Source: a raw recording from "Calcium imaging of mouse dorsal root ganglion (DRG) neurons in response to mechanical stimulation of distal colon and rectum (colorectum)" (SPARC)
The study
The authors keep mouse colorectum, spinal nerves and DRGs connected ex vivo in warm Krebs solution, stimulate the colorectum by distension, mucosal shear or chemicals, and image whole ganglia to find which neurons respond and where they lie.

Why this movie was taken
It is one of many raw recordings collected to survey colorectal afferents across ganglia, not chosen for what it shows. It films the L6 DRG of a 23-week male (zymosan group). VGLUT2 sensory neurons express GCaMP6f (brighter when calcium rises); only a small share serve the colon. The stimulus, read from the file name, is probably graded distension (15 to 60 mmHg steps); onset times are not recorded. Top: widefield fluorescence, reduced in size. Bottom: the same field aligned, showing each spot's rise over baseline relative to its surroundings (black none, white 5%), lightly smoothed; it hides whole-field changes, and movement, focus shifts or debris can light it up. Rings or crescents there are probably dust on the optics. 175 frames cover about 35 s (timing inferred); one in 12 was kept, so brief events can be missed. Scale unknown.

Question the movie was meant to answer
Do any neurons in this ganglion change calcium during the recording, and if so which, when and for how long?

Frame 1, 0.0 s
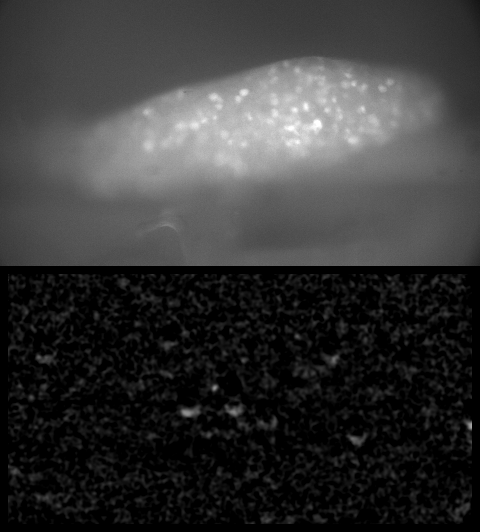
This L6 dorsal root ganglion houses the cell bodies of sensory neurons whose axons run out to peripheral targets and back to the spinal cord; a minority serve the colorectum. Distension is expected to open mechanically gated channels in colorectal endings, firing action potentials that travel up the axon. When those spikes invade the soma, voltage-gated calcium channels open, and GCaMP6f brightens within a fraction of a second, then fades over roughly a second or more as calcium is cleared. The experiment asks which somata receive such traffic as pressure probably steps from 15 to 60 mmHg.

At the start, many VGLUT2 neurons glow as discrete round somata within the ganglion, blurring toward its ends and lower flank where tissue lies out of focus. Their uneven brightness probably reflects reporter expression, depth and resting calcium, so a bright cell is not necessarily firing. The ganglion looks largely quiet in the relative-change map. One compact, soma-sized spot in its left-central part stands above baseline and may be a neuron with modestly raised calcium, though a small shift could mimic it. The broader crescents nearby are probably dust, not neurons. Whether that spot decays or recurs will be the first test.

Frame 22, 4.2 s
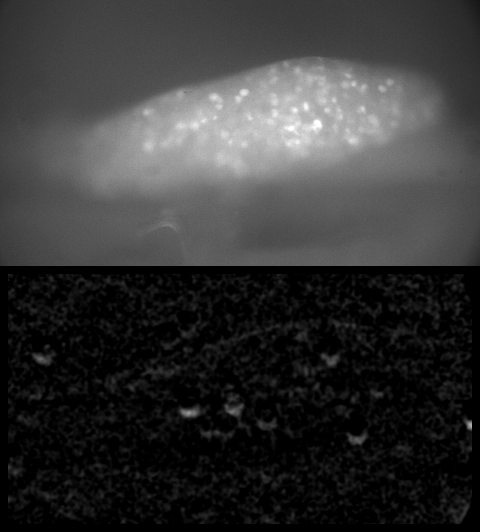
Two small, brief calcium rises open the recording, and the ganglion then falls quiet. The left-central soma seen at the start fades over about a second, dropping to less than half by 0.8 s with only a trace left by 1.6 s. With its rise unseen, it looks like the tail of a transient that began before recording. A second neuron, near the ganglion's upper border, brightens by about 2.5% at 0.2 to 0.6 s and decays over the next second. In DRG somata of the same mouse line, single spikes raise GCaMP6f by more than 3%, and it recovers in 1 to 2 s (PMC6513768), so one or a few spikes would explain each rise.

The ganglion keeps its position throughout and the crescents hold their places and brightness, which supports dust rather than neurons. The faint line that emerges along the upper border from about 2 to 3 s follows the tissue edge, not a cell body. With no sign that the bowel is pulling on its nerves, these brief rises are probably ongoing activity rather than a response to distension; after about 2 s no soma adds a new one.

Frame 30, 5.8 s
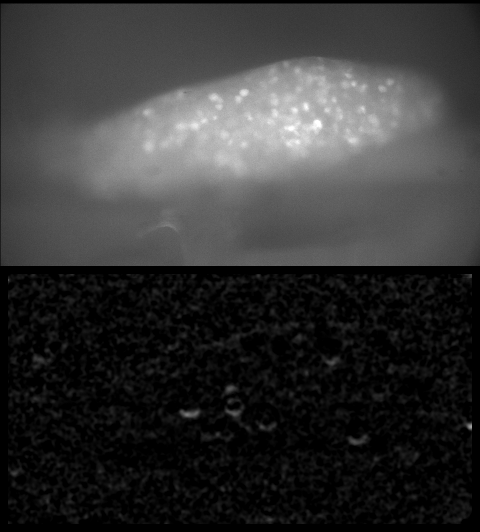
No neuron in the ganglion shows a convincing calcium rise in this interval; what changes is mainly the tissue's position. The line along the upper border fades after about 4.4 s, while the crescents across the field thin and dim together from about 5.6 s. Separate neurons would be unlikely to change in step like this, but fixed dust would as the ganglion moves beneath it and the frames are realigned. Bath flow could cause such movement, or the bowel might be tugging on its nerves as it begins to fill, but the frames cannot tell these apart.

One small spot strengthens from 5.6 to 5.8 s beside the central dust ring. It is about the size of a soma, so a sensory neuron there may be starting to admit calcium as spikes arrive. However, it emerges from a faint arc already present and coincides with the shift, so displaced dust is at least as likely. A calcium transient should outlast or occur without such movement and then decay smoothly.

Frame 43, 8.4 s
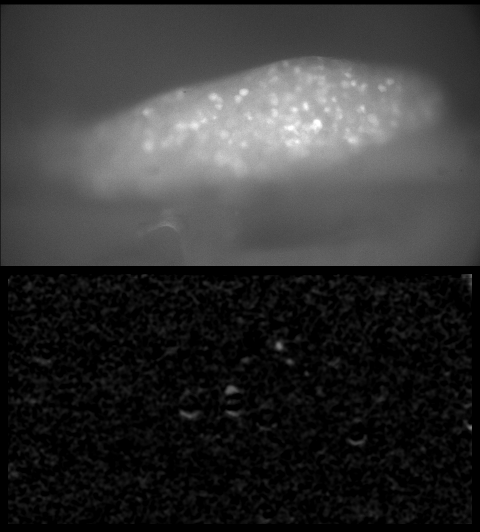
One sensory neuron in the upper-central ganglion has probably begun to fire repeatedly, while its left neighbour answers only briefly. The upper-central soma brightens from about 6.0 s, peaks near 7.0 to 7.6 s roughly 4 to 5% above baseline, and eases only slightly by 8.4 s. GCaMP6f should dim noticeably over about 1.5 s if calcium entry stopped, so this near-plateau suggests repeated spikes are reopening the soma's calcium channels, as in a slowly adapting afferent. The left neighbour, the soma that flickered just after the start, rises by about 2.5% at 6.2 to 6.6 s and is gone by about 7.8 s, as after one or a few spikes.

Both begin within about half a second of a shift that moves the whole ganglion by more than half a soma width and then holds it there. A distended bowel pulling on its nerves would do this, so a first pressure step is a good explanation, though pressure is unseen. Movement alone is unlikely to produce the signals, since one fades while the displacement lasts.

The spot beside the central dust ring persists as the ring's upper cap without decaying, which favours dust.

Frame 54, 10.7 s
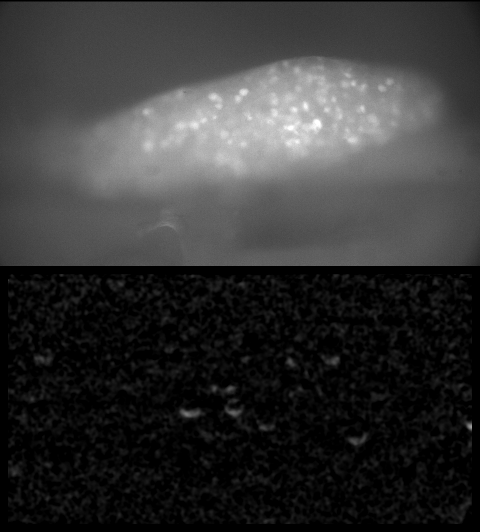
The upper-central neuron is probably adapting and clearing its calcium. Its spot weakens from about 9.1 s, is down to about half by 9.7 s and is near background by 10.5 s. A fade over a second or so fits GCaMP6f following calcium as pumps and internal stores remove it. The ganglion stays displaced until about 10.5 s and only then slips back, so most of this decline came while the pull was still held. If displacement tracks bowel pressure, firing fell through adaptation rather than because the stimulus ended. The displacement lasted about 5 s, the length of each distension step used in this type of preparation (PMC6513768).

The weaker spot beside the neuron neither peaks nor decays with it, so a response there remains unproven.

From 10.5 s a compact spot appears next to the central dust ring, at the left-central soma that was bright when recording began. It may be admitting calcium again, but the tissue is moving at that moment. The crescents thicken together and the arc growing to the right of the upper-central cell looks like dust too.

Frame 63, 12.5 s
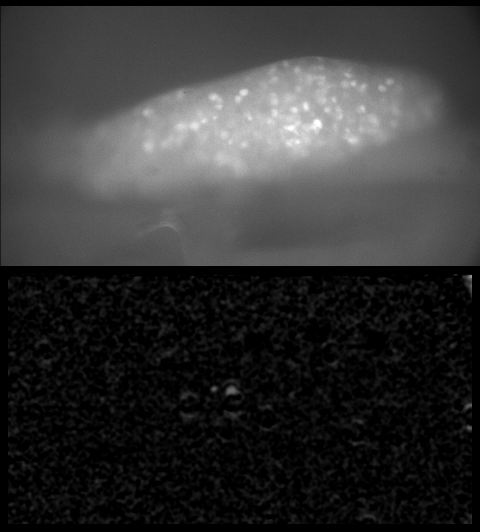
The left-central neuron is probably admitting calcium, in a run of separate small steps. Its spot is weak at 10.7 s, clear by 11.1 to 11.3 s, dips slightly, and peaks again at 11.9 to 12.1 s at nearly 4% above baseline. Stepwise climbing over more than a second suggests calcium summing from a few spikes or short bursts rather than a single one. It is the same soma that was bright when recording began.

The ganglion lies close to its starting position through most of this rise, between two episodes of displacement. A steady pull on the bowel is therefore not what drives it; the neuron may fire spontaneously, answer a release of stretch, or serve another target.

From 12.3 s the ganglion is displaced again and by 12.5 s the dust crescents break into faint rings. The spot stays in place on the tissue, which favours a real soma, and its dimming at 12.5 s may be early calcium clearance. A larger spot just to its right appears inside the dust ring with the shift, so it is not counted. The upper-central neuron is only just detectable again by 12.5 s.

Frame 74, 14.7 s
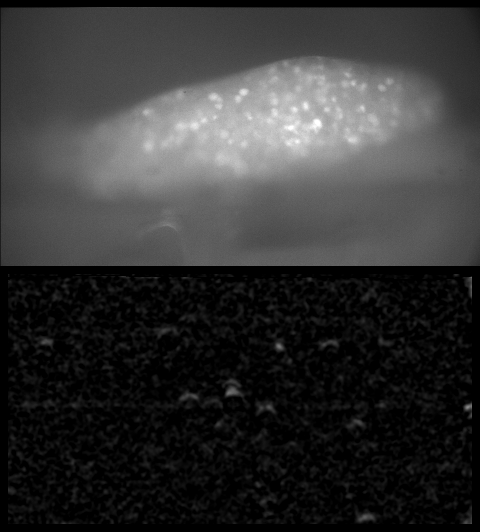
The upper-central neuron has probably begun a second bout of calcium entry while the left-central neuron clears its own. The left-central spot weakens by 12.9 s and is lost by about 13.3 s, so its response lasted nearly 3 s, with a fade that fits GCaMP6f after spiking stops.

The upper-central soma brightens from 12.5 s, a few tenths of a second after the ganglion is pulled aside again, and holds at about 3.4% above its resting level to 14.7 s. The displacement is larger than the first, about one soma width, and is also held, so a second, stronger distension step is the likeliest cause. The response is no larger than the first although the tissue moved further, which argues against movement as the source of the signal.

The left neighbour brightens from 13.5 s, peaks near 13.9 s at about 2% and is gone by about 14.7 s. Like its rise at 6.4 s, this looks like one or a few spikes, now about a second into the displacement.

The large spot in the dust ring persists as a crescent-shaped cap, which favours dust. A faint patch below that ring is too weak to call.

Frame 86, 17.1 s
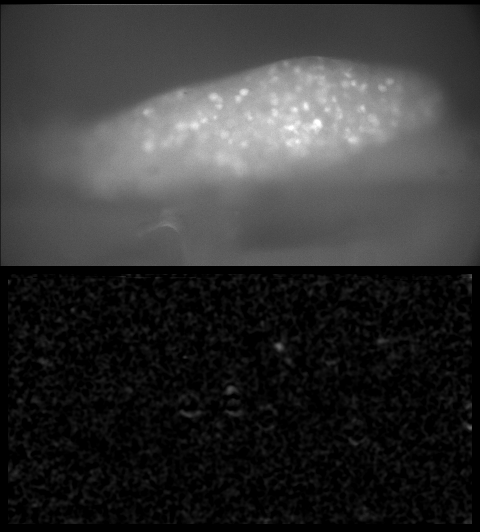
The upper-central neuron is probably still receiving spikes, which keep reopening its calcium channels. Its compact spot persists with little net change from 14.7 to 17.1 s, so this second bout has lasted more than 4 s. Such a plateau outlasts the clearance expected after a single brief burst and fits sustained firing by a slowly adapting afferent. Unlike the first bout, it does not fade while the ganglion is held in its displaced position.

The hold ends abruptly at about 17.0 s, nearly 5 s after it began, when the ganglion slips back and the dust crescents give way to lower arcs. The spot stays on the same part of the tissue and is still bright at 17.1 s, which favours a real soma.

A faint spot far to the right on the upper border flickers near 14.9 s and again toward 17 s. It may be a neuron firing occasionally, but it is barely above noise.

The faint patch below the central dust ring lasts to 16.7 s but fades with the shift, so it is probably not a neuron. The left-central neuron shows no clear second response.

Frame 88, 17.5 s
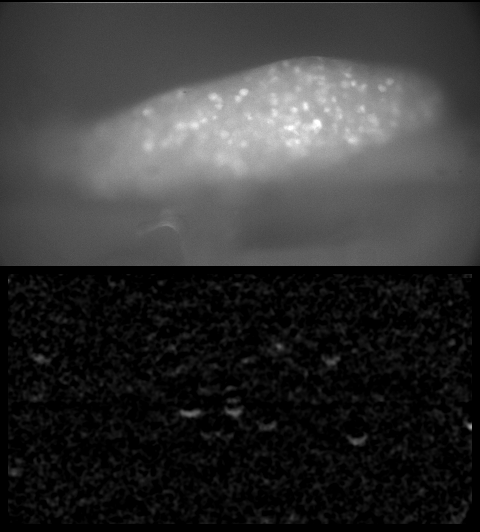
The upper-central neuron is probably starting to clear calcium from its second bout. Its spot stays on the same part of the tissue but dims from 17.1 to 17.5 s, and is still well above background. The ganglion has just slipped back toward its starting position and has already settled there by 17.3 s. The dimming therefore follows the release of the pull, as expected if the stretched endings were unloaded, spikes stopped and pumps and stores began to remove the calcium. A signal made by misalignment would have changed at once with the movement. A focus change remains possible over so short an interval.

The lower dust arcs all strengthen together across the field, too much in step for separate neurons. The small spot at the top of the central ring weakens as the arcs below it grow, so it is more likely dust than renewed activity in the left-central neuron. Faint streaks to the left of the upper-central cell are too weak to count as new responders.

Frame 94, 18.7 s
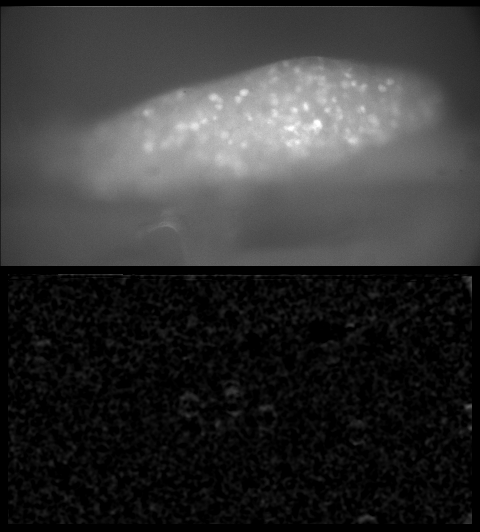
The upper-central neuron has probably finished most of its clearance after a second bout of nearly 5 s. Its spot falls to less than half by 18.1 s and is close to background by 18.5 s. The half-fall takes about a second after the ganglion slipped back at 17.0 s, within the 1 to 2 s in which GCaMP6f recovers in DRG somata (PMC6513768). Over the same interval the dust arcs hold nearly steady, so sideways movement is an unlikely cause. The order differs from the first bout: there the fade began while the ganglion was still displaced, as in adaptation, whereas here firing seems to have lasted until the stimulus eased. A slow focus drift would leave the dust unchanged, but would not readily be timed to the release.

The ganglion shifts again at 18.7 s, when the arcs collapse together into faint rings; this is the third such displacement. The neuron has not yet brightened in this new position, and no other soma shows a convincing rise.

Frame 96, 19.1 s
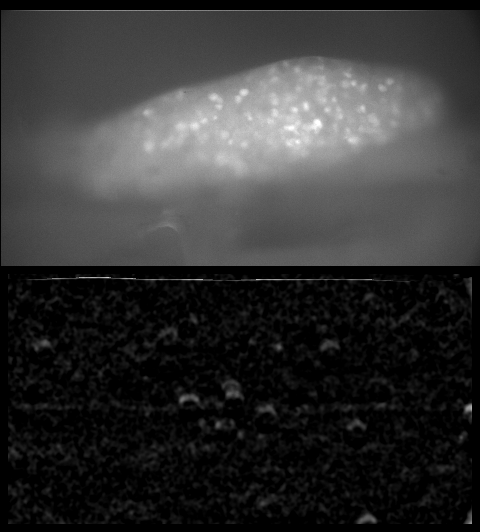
The upper-central neuron is probably starting a third bout of calcium entry. Its compact spot is barely detectable at 18.9 s and clear by 19.1 s, when the soma has climbed to roughly two thirds of its previous rise. The ganglion completes its third displacement by 18.9 s, now more than a soma width and the largest so far, and the dust crescents then change little while the spot strengthens. That order fits spikes beginning as the bowel is stretched, since GCaMP6f brightens within a couple of hundred milliseconds.

The left neighbour is also just beginning to brighten at 19.1 s, still faintly. It responded only briefly during the two earlier displacements, so whether it now sustains its rise is the next test. A weak glow is appearing farther right along the upper border, too near a dust crescent to call.

The patch below the central dust ring strengthens together with the crescents, having vanished at the 17.1 s shift. This dependence on tissue position supports my view that it is not a responding neuron. The left-central neuron shows no separable new rise.

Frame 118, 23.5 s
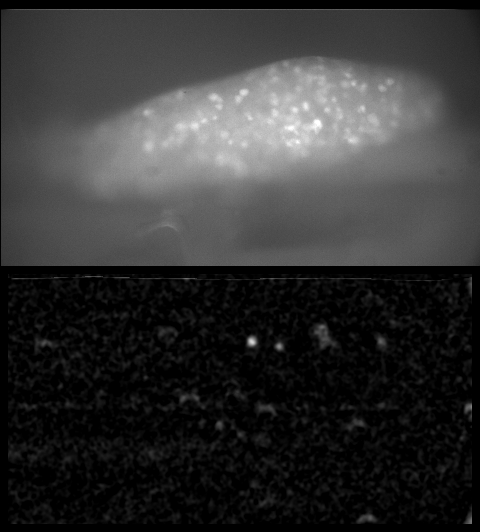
Several sensory neurons along the ganglion's upper border are now probably admitting calcium together, the clearest response of the recording. Between 19.1 and 19.9 s the upper-central cell's left neighbour brightens strongly, joined by a compact spot farther right and a diffuse patch between. The dust crescents barely change during this onset, so movement is an unlikely cause. Such synchrony suggests a shared input, perhaps a new distension step crossing several afferents' thresholds, although pressure is unseen and a tug on the nerve could also excite them.

The left neighbour stays bright through 23.5 s apart from a brief dip at 22.1 s, and the upper-central cell's plateau passes 4 s, supporting a third bout. Both outlast GCaMP6f's decay, so spikes probably keep arriving, as in slowly adapting afferents. The rightmost cell weakens after about 21 s, perhaps adapting. The patch may be one or more deeper somata, but its lower part overlaps a dust crescent. By 23.5 s the crescents dim while these spots persist, further favouring real cells.

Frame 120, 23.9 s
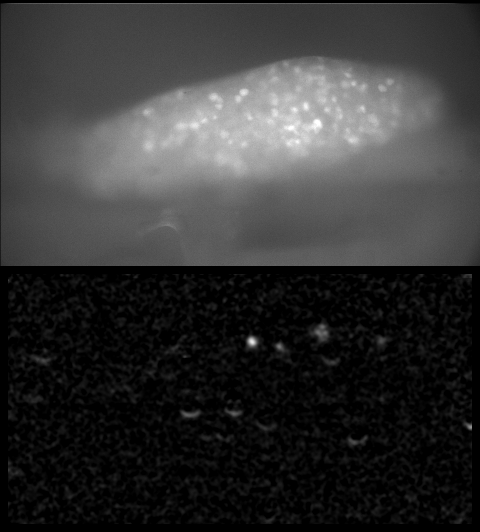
The left neighbour is still holding its calcium high more than 4 s after the shared onset, just as the pull on the ganglion lets go. Its spot stays equally bright and in place on the tissue from 23.5 to 23.9 s, while the dust crescents flip from upper caps to lower arcs. The ganglion has slipped back toward its starting position after being held for about 5 s, the third such episode, as if a pressure step has ended. Calcium should lag behind such a release, so an unchanged soma at this moment is consistent with a real signal.

The same movement helps resolve the diffuse patch. Its lower tail disappears as a separate dust arc emerges below, leaving a rounded, blurred glow that is better explained by one or more deeper somata with raised calcium.

The upper-central cell dims slightly by 23.9 s, and the rightmost cell a little. After a steady plateau, this start at the moment of release suggests unloading of the endings rather than adaptation, though a local focus change could do the same. No new neuron joins.

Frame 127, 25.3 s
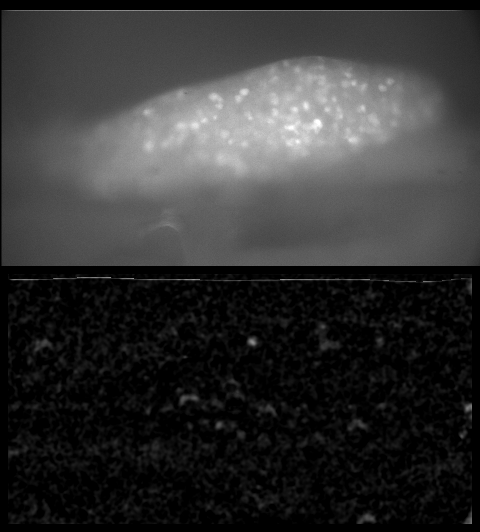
The upper-border neurons are now probably clearing calcium together, as the input that excited them about 5 s ago is withdrawn. The upper-central cell declines from 23.9 s and is close to background by 25.1 s, ending its third bout. The left neighbour starts slightly later, from 24.1 s, and halves by 25.1 s. The deeper patch weakens more modestly and the rightmost cell stays faint. All this follows the ganglion's return at about 23.6 s, and the two clearest cells take just over a second to fall halfway, much as GCaMP6f should once spikes become sparse. Because they held steady until the release, falling pressure explains the shared decline better than adaptation in several afferents at once. The dust arcs hold nearly steady until 24.9 s, so sideways movement cannot explain it, though focus drift could add to it.

A fourth shift follows between 24.9 and 25.3 s, turning the arcs back into caps. The left neighbour stops fading and is just starting to rise again at 25.3 s. The spot below the central ring returns with the shift, so misalignment is likelier than a new response there.

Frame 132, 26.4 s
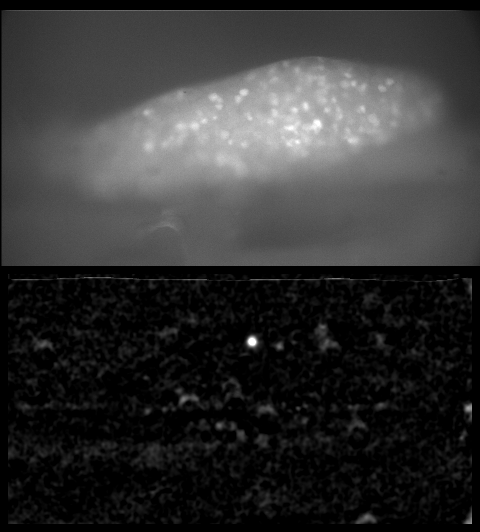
The left neighbour on the ganglion's upper border is now admitting calcium faster than it can clear it, giving the strongest single-cell response so far. It climbs from about 2.5% above baseline at 25.1 s to nearly 8% by 25.7 s and levels near 9% by 26.1 s, well beyond the top of the 5% map. A climb over roughly half a second fits GCaMP6f summing calcium from a denser spike train than in the previous bout, which reached 5 to 6%. The rise begins as the ganglion is pulled aside for the fourth time, at about 25.2 s, to at least as large a displacement as the third. The earlier fade was therefore a lull between stimuli, and a fourth, higher pressure step has probably re-recruited this cell.

The upper-central soma also returns, from 25.5 s, and settles by about 25.9 s close to its earlier plateaus, so this is a full fourth bout. Its similar size each time suggests a cell already near its ceiling at lower stretch, while its neighbour still grows. The deeper patch brightens modestly and the rightmost cell stays faint; both could partly reflect alignment.

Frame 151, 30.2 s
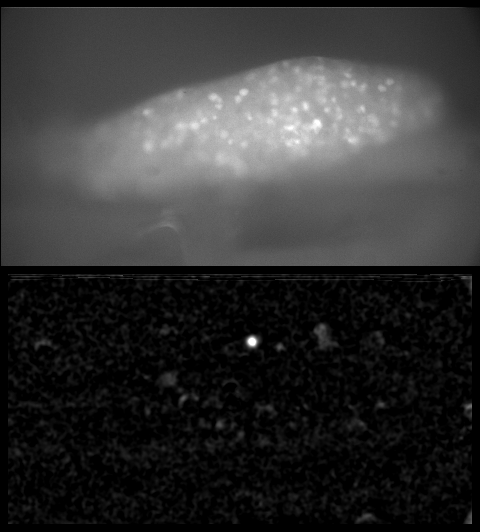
The left neighbour on the ganglion's upper border is probably under sustained spike input, keeping its calcium high for over 4 s after its steep rise. The map is saturated, but the fluorescence itself stays 9 to 10% above baseline from 26.4 to 30.2 s without a clear dip. GCaMP6f should have faded noticeably if firing had stopped, so a slowly adapting afferent under held stretch is plausible, and the ganglion does stay displaced until about 30.0 s. The upper-central cell's fourth bout also persists, easing only slightly.

A diffuse patch in the left-central ganglion may mark one or more deeper neurons admitting calcium slowly. It emerges from about 27.4 s while the dust crescents barely change, then stands out at 30.2 s as the ganglion starts to slip back and those crescents thin. It reaches only about 1%, and slow focus drift could still contribute, as its edges are blurred.

The deeper upper-border patch also survives this shift, which strengthens the case for real somata. The rightmost cell's region brightens to about 28.4 s and fades by 29.8 s, but as a broad, changing smear, so a renewed response is uncertain.

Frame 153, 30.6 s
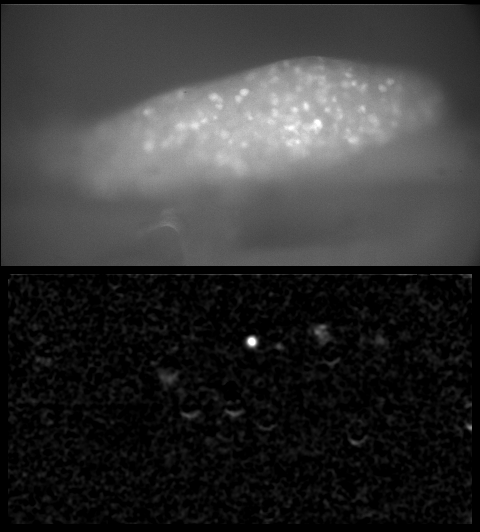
The fourth pull on the ganglion is ending, about 5 s after it began, and the left neighbour is only now starting to lose calcium. The ganglion slips back between 30.0 and 30.6 s, flipping the dust crescents to lower arcs. The left neighbour's map spot looks unchanged because it is saturated, but its fluorescence falls from nearly 10% at 30.4 s to a little over 8% at 30.6 s. A fade that lags the movement fits calcium clearance after spikes thin, though two frames cannot establish it. The upper-central cell is slightly fainter as well. No other neuron clearly starts or stops responding.

That shift tests the weaker candidates. The left-central patch stays on the same tissue while the dust beside it flips, which favours one or more deeper neurons with slowly rising calcium over a displaced dust edge. Its outline becomes more wedge-shaped by 30.6 s, so alignment still affects it and focus drift is not excluded. The deeper upper-border patch also persists. The small spot below the central ring vanishes, as it has in earlier shifts, so it is again unlikely to be a neuron.

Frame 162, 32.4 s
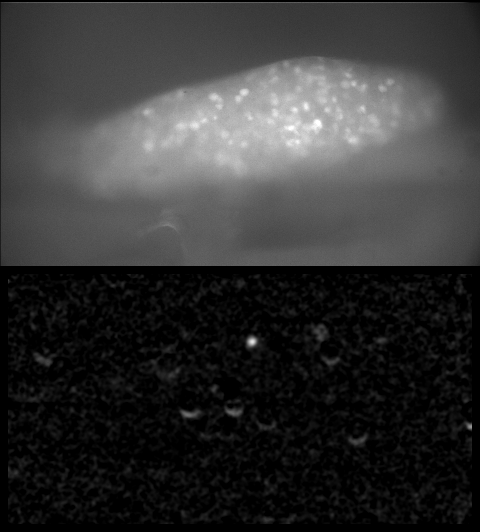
The upper-border neurons are probably clearing calcium together again, now that the pull on the ganglion has been released. The upper-central cell fades from about 30.8 s and is close to background by 31.8 s, ending its fourth bout after about 6 s. The left neighbour falls from about 8% at 30.6 s to near 5% at 32.4 s and is still the brightest soma. Its map spot stays saturated until about 31.2 s, so it seems to start later than it does. This fade is slower than the 1 to 2 s in which DRG somata usually recover (PMC6513768), so some spikes probably still arrive after the stretch has eased: an after-discharge. A very large calcium load could also be slow to clear.

The deeper upper-border patch and the left-central patch also dim slowly. The dust arcs strengthen gradually over the same time, so drift may contribute, especially to these blurred patches.

A faint spot at the left-central soma, at 32.0 to 32.4 s, rises by nearly 2%. It may be another small transient of that neuron, again with the ganglion near its resting position, but it is only just above noise.

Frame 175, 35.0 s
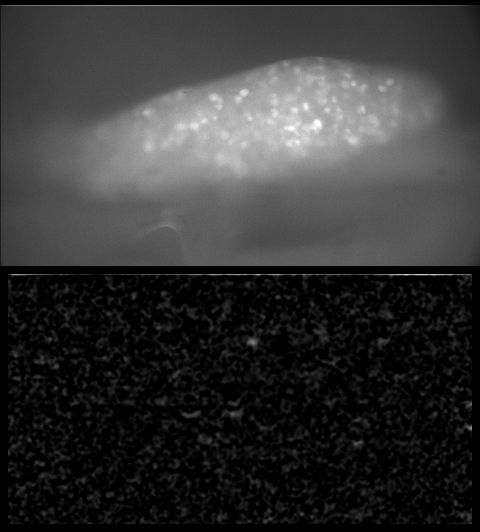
The left neighbour is still clearing calcium as the recording ends, but its spikes probably did not stop with the stretch. Its spot dims to 33.0 s, recovers clearly by 33.6 s from about 3.6 to 5.5%, then fades again to about 3% at 35.0 s. The rebound comes more than 3 s after the ganglion slipped back and implies fresh spikes, so this afferent seems to keep firing after its stimulus eases. The deeper patch is nearly gone by 33.8 s.

The rightmost cell apparently rises again, faint at 33.8 s and clearest at 34.0 to 34.6 s, while the dust arcs hold or weaken. It does so without a new displacement, so it need not share its neighbours' drive. The final frame is noisier, so its last changes are uncertain.

Overall, the upper-central cell brightened with each of four roughly 5 s displacements of the ganglion, and its left neighbour with each, briefly in the first two and strongly in the last two. That timing matches four distension steps, so both are probably colorectal afferents, although pressure itself was not recorded. The left-central and rightmost cells are weaker candidates without that link.

